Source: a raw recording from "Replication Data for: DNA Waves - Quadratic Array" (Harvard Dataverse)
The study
Cell-free polymer biophysics. Purified, fluorescently stained DNA in solution is driven by pressure through a square array of fixed micropillars and filmed. DNA length, concentration, buffer and pressure vary between recordings. Nothing is alive or enzymatically active.

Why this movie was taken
It is one of a pressure series with phage lambda DNA (48.5 kbp), 100 ng/µL in 5x TE with beta-mercaptoethanol (inferred 3%), here at a nominal 1000 mbar; when pressure was switched on or off is unknown. Single-panel widefield fluorescence, 10x, mid-array (inferred from the file name). Grey is DNA-bound dye (YOYO-1 per the paper); brightness roughly follows local DNA amount and illumination. The dark lattice is pillars (pitch about 18 µm); walls are also dark. Scale about 1.60 µm/pixel (inferred). 225 consecutive raw frames, 21.0 ms apart, 19 ms exposure, 27.62 to 32.33 s into a 60 s recording. Contrast is fixed within this movie (gamma 0.8) and not comparable with others. Single molecules are not resolved, flow direction is not recorded, and fluid can pass several pillars between frames, so apparent motion may mislead. The recording was not chosen for its content and may be uneventful.

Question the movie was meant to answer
How is DNA fluorescence distributed across the array at this pressure, and does the distribution change over time?

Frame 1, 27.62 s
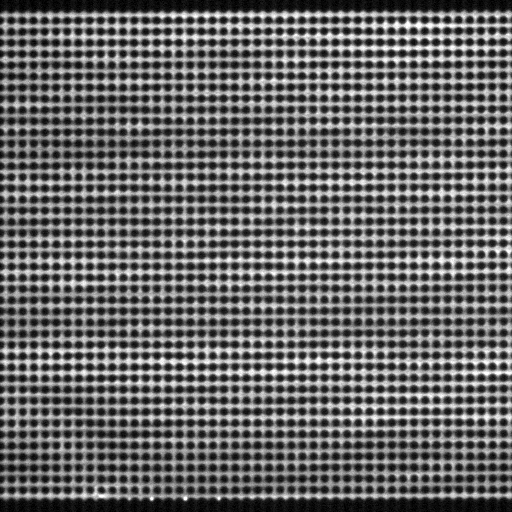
Lambda DNA is suspended here as a crowded polymer solution close to its overlap concentration: a related study puts lambda at 400 µg/mL in 5x TE at about four times overlap (PMC10893274), so at 100 ng/µL the 48.5 kbp coils should be roughly touching, in high-salt buffer that screens their charge. A relaxed coil is only about a micrometre across, but its contour is some 16 µm or more, close to the pillar pitch. Pressure-driven flow through the gaps should shear and stretch the molecules, while entropy recoils them. When stretching outpaces relaxation, they store elastic stress that can deflect the flow even without inertia; in that study's more concentrated DNA, vortices and travelling concentration waves formed. The experiment asks whether that happens at nominally 1000 mbar.

At present DNA fills the array from wall to wall but unevenly. Lanes parallel to the side walls carry more signal than the gaps between neighbouring pillars within a row, consistent with transport along those lanes, though smearing during the exposure could contribute. DNA-richer and poorer bands, a few rows thick and many pillars long, lie across the array, with modest contrast and no strict repeat. They are probably flow-drawn concentration differences, although uneven illumination may add to the broadest ones. Compact bright spots along one wall may be trapped DNA clumps. One frame cannot establish flow or direction.

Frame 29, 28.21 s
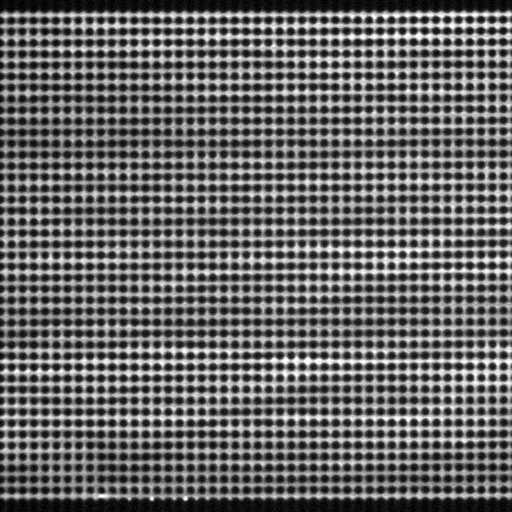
The DNA solution races through the array while a slower wave runs back through it. Along the lanes, DNA-rich stretches shift by about 11 pillar pitches per frame, away from the end nearer the elongated wall deposit. That is roughly 9 to 10 mm/s, so the view is flushed in about 0.1 s. Diffusion cannot do this, because a lambda coil (roughly 0.5 µm²/s in dilute solution, slower when crowded) would need minutes to cross one pitch.

The sheltered gaps between successive pillars behave differently. DNA there rises and falls by about a fifth, in pulses some 14 to 15 pitches apart that creep upstream at about 0.7 mm/s in rows across most of the array, short of the spotted-wall side. Passive DNA cannot move against the flow, so this is probably an elastic wave in which each gap's filling or emptying affects the gap upstream. Neighbouring rows are only loosely linked, so no wall-to-wall front forms there.

The broad distribution hardly changes. A rich zone about two-thirds of the way toward the spotted wall keeps re-forming in nearly the same lanes, and beside it, from about 28.0 s, a slanting band of DNA-rich gaps moves slowly downstream near the exit.

Two compact wall spots stay put. A third empties within about two frames at 27.70 s.

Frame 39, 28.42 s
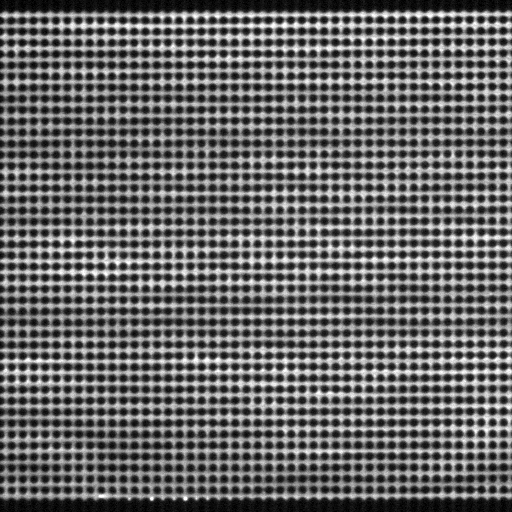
The DNA solution keeps streaming, and the rich zone toward the spotted wall mixes two kinds of enrichment. A rich stretch in one lane stays within a few pitches of one place until about 28.27 s, although the DNA beneath it moves about 11 pitches per frame; the flow must therefore keep renewing it, as in a slow disturbance that gathers DNA locally. It fades by 28.31 s. The stretch that brightens one lane closer to the wall at 28.36 to 28.38 s instead shifts by several pitches in one frame, like DNA carried past, and has largely gone by 28.42 s. Illumination cannot easily explain such brief, lane-sized changes.

On the spotted-wall side of the stream, the slanting band of DNA-rich gaps crosses several rows and leaves near the exit by about 28.4 s. It advances at only about a pitch per frame, a tenth of the lane speed, so it is not a freely carried parcel. Elastic stress or slow exchange between lanes and gaps could hold it back.

Elsewhere pulses in the gaps still creep upstream, while the broad distribution is essentially unchanged. The bright wall deposits stay fixed while neighbouring DNA turns over, consistent with trapping.

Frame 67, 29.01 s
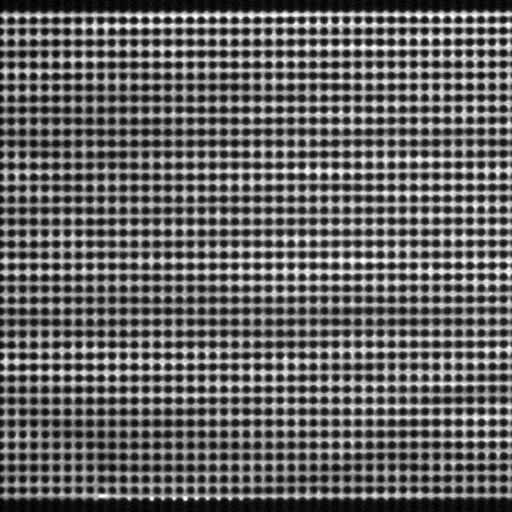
The DNA solution keeps turning over while its large-scale pattern holds, so this interval is fluctuating but statistically steady flow. The intermittent rich stream toward the spotted wall produces bright stretches at 28.71 and 28.90 s in neighbouring lanes, with little between them and a weaker trace by 29.01 s. A DNA-poorer band persists between this stream and the rich region near mid-width. Uneven upstream supply probably maintains these sideways differences; elastic deflection between lanes remains possible. The upstream-running pulses continue in the gaps of most rows, and a further slanting band passes near the exit on the spotted-wall side at about 28.7 to 28.9 s.

Along the spotted wall, DNA is accumulating. Several points one pillar pitch apart brighten gradually from 28.0 to 29.01 s, with no real loss between, and the site that emptied at 27.70 s has refilled. The strongest deposits also gain slightly. Slow loading of each wall-side pocket by passing DNA fits this better than fixed clumps; in a related DNA study, vortices in pillar gaps accumulated and then shed DNA (PMC10893274), although no vortex is resolved here.

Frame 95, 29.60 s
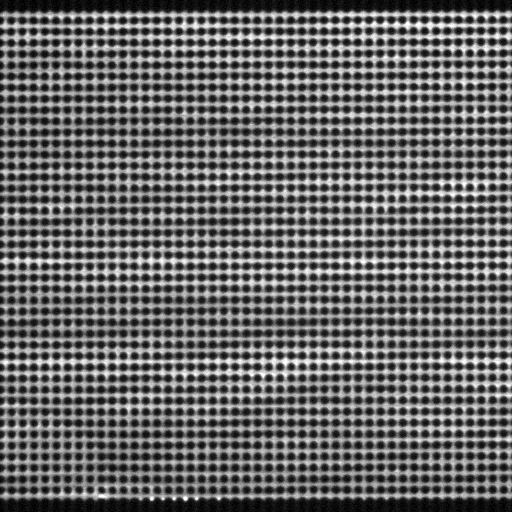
The DNA solution stays in the same fluctuating but statistically steady flow, and the stream toward the spotted wall again delivers DNA in pulses. Its enriched stretch occupies one lane at 29.11 s and mainly the next lane toward that wall at 29.20 s. By 29.41 s DNA is enriched across two or three adjacent lanes, by 29.49 s mostly in a short patch near the exit, and by 29.60 s in a thinner, longer streak. The stream therefore varies in width as well as position. Uneven parcels could explain part of this, but the exit patch coincides with another slanting band of DNA-rich gaps on the spotted-wall side, at about 29.3 to 29.5 s, so a slow, possibly elastic, disturbance reaches the stream itself.

The DNA-poorer band beside the stream persists, so the sideways pattern outlasts many replacements of its DNA, while pulses still run upstream in the gaps elsewhere.

Along the spotted wall, three points empty one after another, at about 29.1, 29.25 and 29.59 s, two of them within a frame or two, while the strongest continue to brighten. Slow filling with abrupt, separate emptying suggests pockets that load until their DNA is shed.

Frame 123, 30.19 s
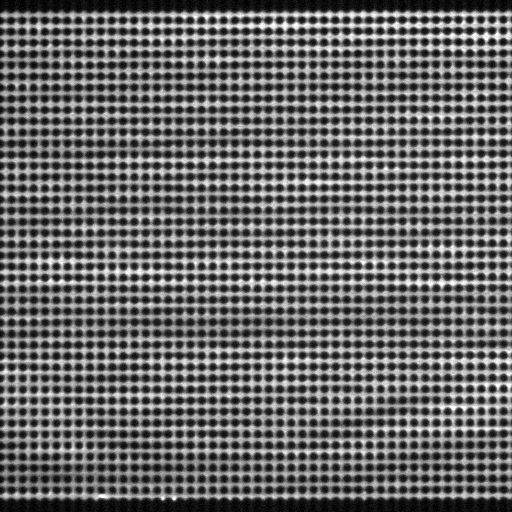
The DNA solution keeps flowing through with its broad sideways pattern largely intact, while the stream toward the spotted wall goes through another pulse and lull. DNA is enriched across a few adjacent lanes at 29.70 s, spread more evenly along the stream at 29.89 s, then concentrated again toward the exit at 30.00 s. By 30.19 s that stream is weak, and modest rich stretches lie several lanes closer to the spotted wall. Those stretches belong to a slanting band of DNA-rich gaps that sweeps slowly downstream from about 29.95 s, at roughly 0.8 mm/s; a shorter one precedes it at 29.65 to 29.85 s. Both move at about a tenth of the speed of DNA in the lanes, which argues against simple carriage and makes slow elastic disturbances, or DNA held back in the gaps, more likely. The DNA-poorer band remains, and the finer pulses still run upstream across the rest of the array.

Along the spotted wall, pockets are emptied in neighbouring pairs: two by about 29.78 s and two at about 29.98 s, including the brightest, each of these four losing its DNA within a frame or so. By 30.19 s only two bright points remain, plus the elongated deposit, which has not moved. Drag or a collapsing recirculation could release them, and the pairing suggests that one emptying triggers the next. Bleaching is less likely, because neighbouring points in the same light persist.

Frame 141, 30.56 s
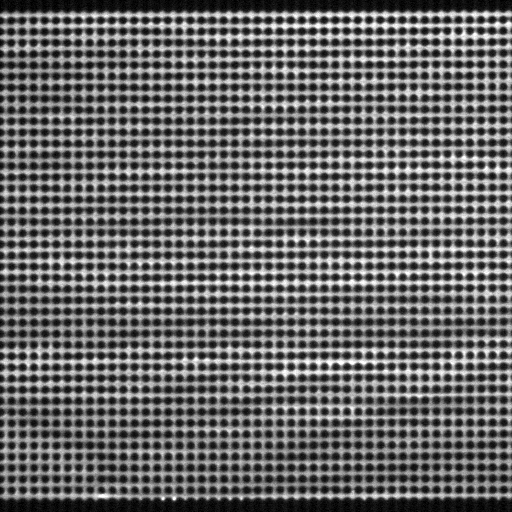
The DNA solution keeps flowing in the same fluctuating but steady state, and the stream toward the spotted wall recovers from its lull. DNA is enriched there again by 30.31 s, forms a nearly continuous streak in one lane at 30.37 s, breaks into shorter stretches by 30.44 to 30.50 s, and is strong again at 30.56 s in essentially the same lane. This return argues against a lasting sideways displacement at 30.19 s and favours a persistent upstream supply delivering uneven parcels, though brief elastic deflections remain possible.

The 30.37 s streak spans some twenty pillar pitches, far longer than one fully stretched lambda molecule (roughly 16 to 20 µm), so it must be a concentration stripe of many molecules. DNA travels about ten pitches during one exposure, so up to half of that length may be smear.

The DNA-poorer band persists. Pulses continue upstream in the gaps of most rows, and by about 30.5 s a new slanting band is gathering across rows beside the stream. The elongated wall deposit and two bright points stay put, while emptied pockets between and beside them begin to reload.

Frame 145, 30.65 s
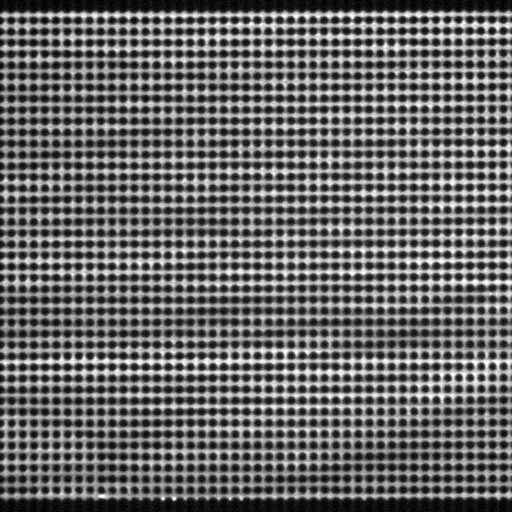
The DNA solution develops a particularly clear slanting front, another of the slow bands that keep crossing the spotted-wall side of the stream near the exit. From 30.56 s DNA-rich gaps align across about ten rows, roughly three pitches further downstream for each row toward the stream, with a DNA-poor pocket on the spotted-wall side. The front moves downstream at a little over one pitch per frame, about 1 mm/s, whereas DNA in the lanes covers about eleven. It therefore cannot be a parcel carried at the fluid's speed.

DNA filling the normally poorer gaps means enrichment reaches beyond the fast lanes. Elastic stress pushing fluid sideways could do this while travelling slower than the fluid; slow exchange between lanes and poorly flushed gaps could also delay a front. The earlier bands with a similar slant favour a recurring disturbance over a chance parcel, although their spacing is irregular.

Meanwhile the stream draws out into a streak over twenty-five pitches long in its usual lane, part of that length being exposure smear. The wall deposits stay held.

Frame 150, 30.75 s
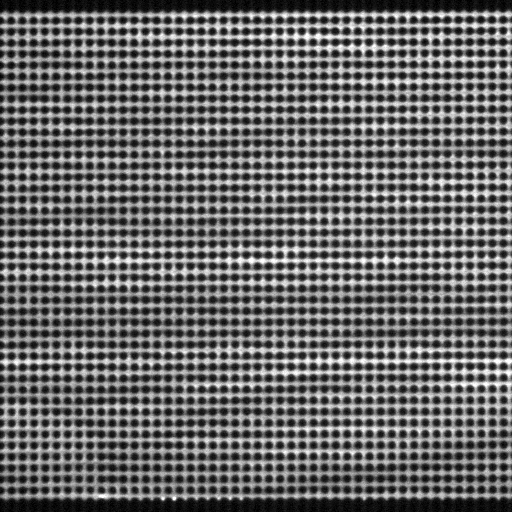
The DNA solution carries the slanting front on toward the exit. The front advances at a little over one pillar pitch per frame, about 1 mm/s, and the DNA-poor pocket on its spotted-wall side shrinks toward the exit corner as DNA-rich gaps take its place. By 30.75 s the part nearest the stream has reached the end of the view, but the part closer to the spotted wall is still strong and still advancing, so the front is leaving rather than breaking up.

Streaks of DNA travel the same way and far faster. One runs along the usual stream lane between 30.65 and 30.71 s, and another enters the mid-width lane from the upstream end at 30.71 s and reaches well past midway by 30.75 s, consistent with the 9 to 10 mm/s of DNA in the lanes.

The front thus lags the fluid nearly tenfold. That suits a slow elastic disturbance sustained by DNA flowing through it, though DNA held in poorly flushed gaps could also delay it. Away from it, gap pulses in most rows keep moving upstream, so slow patterns of opposite direction coexist in the array. The brightest wall deposits stay held.

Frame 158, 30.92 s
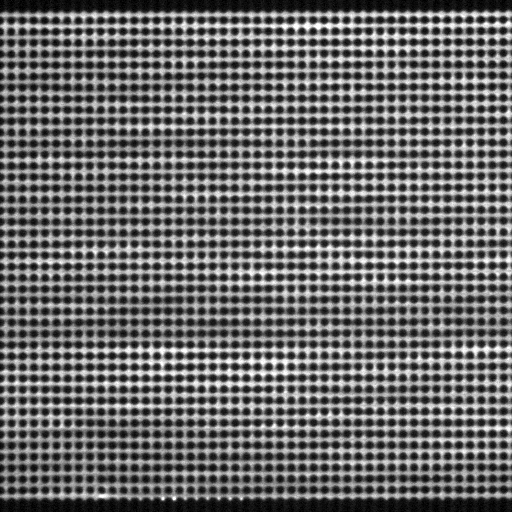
The DNA solution switches from a narrow streak to a broader patch in the persistent stream, then carries on in the same fluctuating state. The slanting front finishes leaving: its last DNA-rich gaps, nearest the spotted wall, pass the exit by about 30.9 s and the DNA-poor pocket ahead of them has filled. The lane-long streak of 30.75 s breaks up by about 30.82 s. Between 30.84 and 30.92 s DNA becomes enriched across about three neighbouring lanes, mainly in the upstream half of the view, including some gaps between pillars.

That patch stays in view far longer than one transit of the lane DNA, less than 0.1 s, so fresh DNA must be passing through it. It is better read as a slow local gathering of DNA, perhaps where elastic stress slows or diverts the flow, than as one uneven parcel, though a run of rich parcels would look similar.

The mid-width streak also shortens and fragments, with pieces toward the downstream end. The poorer band beside the stream persists, gap pulses still run upstream elsewhere, and the main wall deposits remain held.

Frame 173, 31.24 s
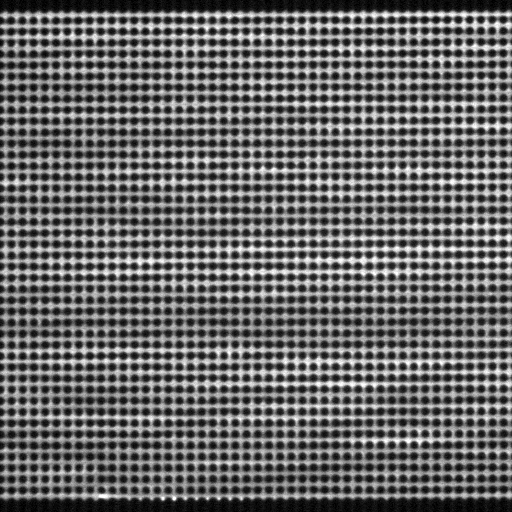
The DNA solution shifts the broad enrichment of 30.92 s downstream, but more slowly than the DNA itself flows. The patch, about three lanes wide, lies mainly in the upstream half at 30.92 s, past midway by 30.98 s and near the downstream end by 31.03 s, some 3 to 4 mm/s. DNA in the same lanes moves at about 9 to 10 mm/s and crosses the whole view in less than 0.1 s, so this cannot be one passively carried parcel. Either successive rich parcels overlap, or a slower disturbance gathers DNA as it passes.

The stream then weakens by about 31.07 to 31.13 s and carries another rich patch by 31.19 s, so it remains pulsed. By 31.24 s DNA forms long rich stretches near mid-width and a shorter one well toward the spotted wall, while the poorer band between stream and mid-width persists. The upstream-running pulses continue in the gaps of most rows.

Along the spotted wall, the elongated deposit and two bright points hold, while the emptied pockets beside them have brightened steadily since about 30.0 s. Such slow, parallel refilling suggests recirculating pockets collecting passing DNA rather than fixed clumps.

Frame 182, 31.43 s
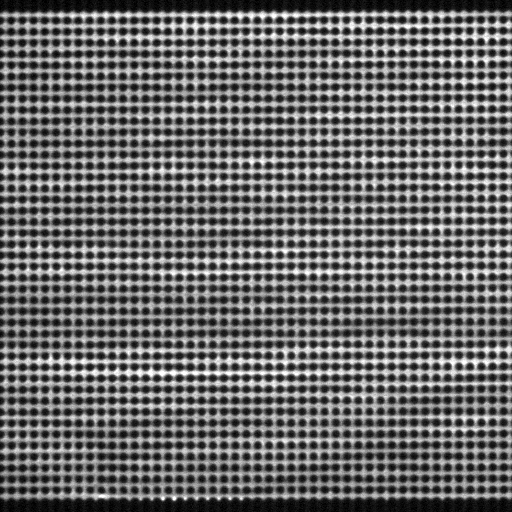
The DNA solution stays in its fluctuating but statistically steady flow, and the persistent stream delivers another strong pulse. DNA is enriched there in shifting lengths from 31.28 to 31.32 s. A bright stretch then enters one stream lane at the upstream end by 31.40 s, and by 31.43 s it forms a nearly continuous streak reaching past midway. Its forward edge gains about ten pitches per frame, so here a single DNA-rich stripe can be followed at 9 to 10 mm/s, carried with the fluid. The short rich stretch well toward the spotted wall is gone by 31.43 s, and the mid-width stretches have rearranged.

This fast stripe fits uneven supply. Supply alone does not explain the slow pulses in the gaps, which still run upstream through most rows and probably reflect elastic coupling between gaps. The poorer band persists.

The elongated wall deposit stays in place and keeps its brightness within its usual small fluctuations, and the row of points beside it continues to fill.

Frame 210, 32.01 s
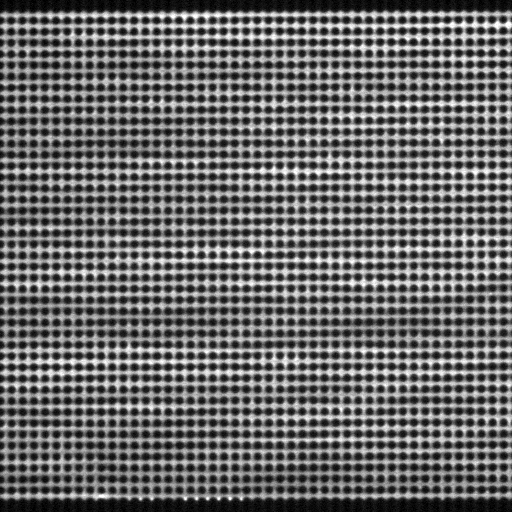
The DNA solution stays in its pulsed, statistically steady flow. At the speed of DNA in the lanes, the strong stripe of 31.43 s should be flushed out within about 0.1 s. The enrichment that lingers in the stream's downstream part at 31.53 s and near the exit at 31.62 s is instead slow: with DNA-rich gaps beside it, it forms another slanting band advancing at roughly 0.7 mm/s. At 31.72 s a thin stripe appears about two lanes nearer the spotted wall; the stream then weakens and is moderately refilled by 32.01 s. Mid-width lanes carry long rich stretches at 31.91 s that remain, rearranged, at 32.01 s. The poorer band looks shallower around 31.83 s but re-forms, and gap pulses keep running upstream elsewhere, so slow disturbances accompany the uneven supply.

Along the spotted wall, the two brightest points, in neighbouring pockets, empty at 31.76 to 31.78 s, within about two frames of each other, after brightening slowly since the start. Neighbours and the elongated deposit remain. Slow loading followed by paired, abrupt release again suggests shedding from coupled pockets, rather than bleaching.

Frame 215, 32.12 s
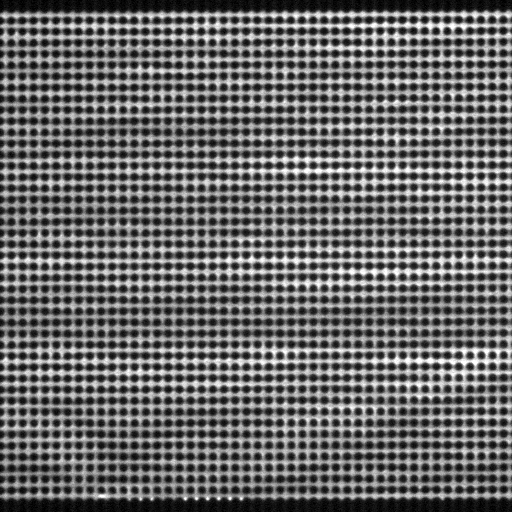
The DNA solution builds another strong slanting band, the latest of several on the spotted-wall side of the stream. Through 32.06 to 32.10 s, rich stretches in the stream gather past midway. By 32.12 s DNA is concentrated near the downstream end, and a stepped band of DNA-rich gaps between pillars trails from it toward the spotted wall, across roughly six lanes or more.

The lanes nearer that wall lag upstream, as expected if a disturbance travels obliquely through neighbouring rows or if exchange with the gaps is slower there. Bands with this same slant have returned at irregular intervals of about 0.3 to 0.8 s, always in the downstream half. That repetition favours a recurring instability of the DNA solution, probably elastic, over chance parcels, but the spacing is too uneven for a regular wave.

Mid-width rich stretches also lie further downstream, gap pulses in the rest of the array still run upstream, and the poorer band beside the stream persists. Along the spotted wall, the remaining bright points and the elongated deposit stay held, and the two emptied pockets have not refilled.

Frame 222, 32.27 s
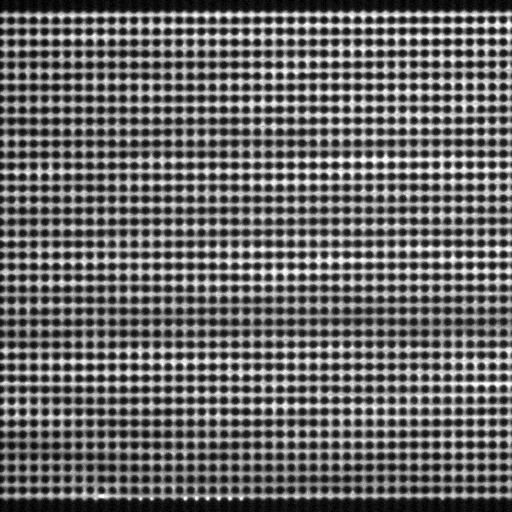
The DNA solution moves the strong slanting band toward the exit. The DNA-rich gaps on the band's spotted-wall side advance by about one pillar pitch per frame, roughly 0.7 to 1 mm/s, while DNA in the fast lanes travels about eleven pitches in the same time. The mid-width streak that seems to shift by only a few pitches in one frame is therefore not a reliable measure of the fluid's speed; it may mix passing stripes with slower enrichment.

As at 30.65 s, the front lags the fluid about tenfold, and the DNA-poor pocket on its spotted-wall side shrinks toward the exit and is mostly refilled by about 32.2 s. Its similarity in slant, speed and fate to the earlier bands suggests a shared cause. That is probably an elastic disturbance slower than the fluid, though DNA held back by slow exchange with poorly flushed gaps is not excluded.

By 32.27 s the downstream stream is weak, leaving only a short stripe near the exit. The poorer band persists, and the wall deposits are unchanged.

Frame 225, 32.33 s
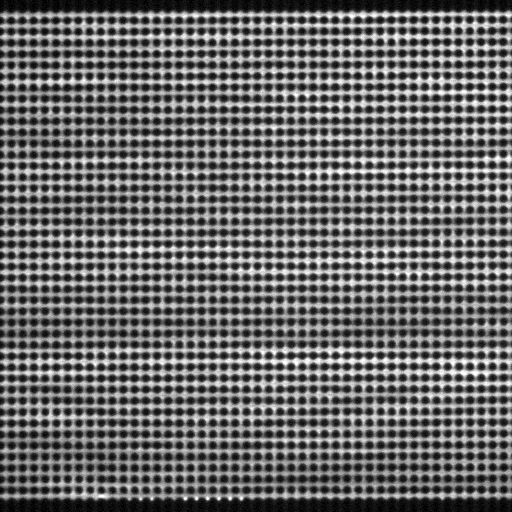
The DNA solution ends the recording in the same fluctuating but statistically steady flow, with the persistent stream recovering from its lull. The short stripe near the exit is largely gone by 32.31 s. DNA then enriches two or three adjacent stream lanes around and past midway by 32.31 s, and by 32.33 s it occupies longer stretches there and nearer the exit. Recovery within about 60 ms fits lanes flushed at 9 to 10 mm/s. Mid-width segments also rearrange, the poorer band persists, and no new slanting band appears in these few frames.

Overall, DNA distribution changes rapidly within lanes while its broad sideways pattern lasts the whole 4.7 s. Uneven upstream supply plus shear probably explains the fast stripes. It does not explain the slow patterns: pulses running upstream through the gaps of most rows, and slanting bands returning near the exit on the spotted-wall side. Both move at under or about 1 mm/s through fluid ten times faster, which points to elastic disturbances, only partly ordered. The elongated wall deposit stays held, and the wall pockets continue to load.

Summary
Stained lambda DNA, a polymer solution near its overlap concentration, is driven through the pillar array. Along the lanes it moves at about 9 to 10 mm/s, some 11 pillar pitches per frame, and crosses the view in less than 0.1 s, far too fast for diffusion. Rich zones near mid-width and toward the spotted wall, with a poorer band between them, nevertheless persist from 27.62 to 32.33 s.

Two slow patterns ride on this flow. In about three-quarters of the rows, DNA in the sheltered gaps between pillars pulses by about a fifth, and the pulses, 14 to 15 pitches apart, run upstream at about 0.7 mm/s. On the spotted-wall side of the rich stream, slanting bands of DNA-rich gaps move downstream at about 1 mm/s, passing near the exit at roughly 28.1, 28.75, 29.45, 29.7, 30.05, 30.7, 31.5 and 32.15 s. The stream itself is pulsed, with a lull around 30.19 s and streaks at 30.37, 30.75 and 31.43 s. Along the wall an elongated deposit persists while DNA in neighbouring pockets slowly builds up and is abruptly lost.

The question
DNA fills the array from wall to wall, with modest enrichment in stripes a lane or a few lanes wide. The distribution changes within lanes from frame to frame, but its broad sideways pattern hardly changes over 4.7 s. Uneven illumination is unlikely to be its main cause, because companion recordings at other pressures show different lane patterns: the lanes of the stream are among the dimmest at 66 mbar. Waves are present but only partly ordered: upstream pulses are loosely linked between neighbouring rows, and the slanting bands recur irregularly, 0.3 to 0.8 s apart. No wall-to-wall front forms, and vortices cannot be resolved. The lane speed is inferred from frame-to-frame matches; it is supported by the proportionate speeds at 422 and 522 mbar (about 4 and 5 mm/s). Brightness gives no absolute concentration, exposure smears lane features over about ten pitches, and 4.7 s cannot show slow trends.

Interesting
1. Gap pulses run against the flow. Passive DNA cannot do this, so elastic coupling between gaps is the likely cause; an elastic wave propagating upstream from a cylinder has been reported in other work (cited in PMC10893274). The upstream pattern is absent at 66 mbar, confined to some rows at 422 and 522 mbar, and widespread here. At 2000 mbar it is not clear, perhaps because changes there are faster than the frame rate. Motion is well supported; mechanism is not. Test with faster imaging, flow tracers and polarization.

2. Wall pockets, one pillar pitch apart, fill over one to several seconds and most empty within a frame or two, often in neighbouring pairs: about 29.6, 29.76, 29.98 and 31.77 s. This resembles the accumulation and shedding of DNA by gap vortices in a related array (PMC10893274). The sawtooth is clear; the vortex is a guess. Test with tracer beads, high magnification and wall passivation.

3. The slanting bands lag the fluid about tenfold. They could be elastic disturbances or DNA held back in poorly flushed gaps. Confidence in the lag is fairly high, in the cause low to moderate. Test with dilute or short DNA at matched flow, and by reversing flow.

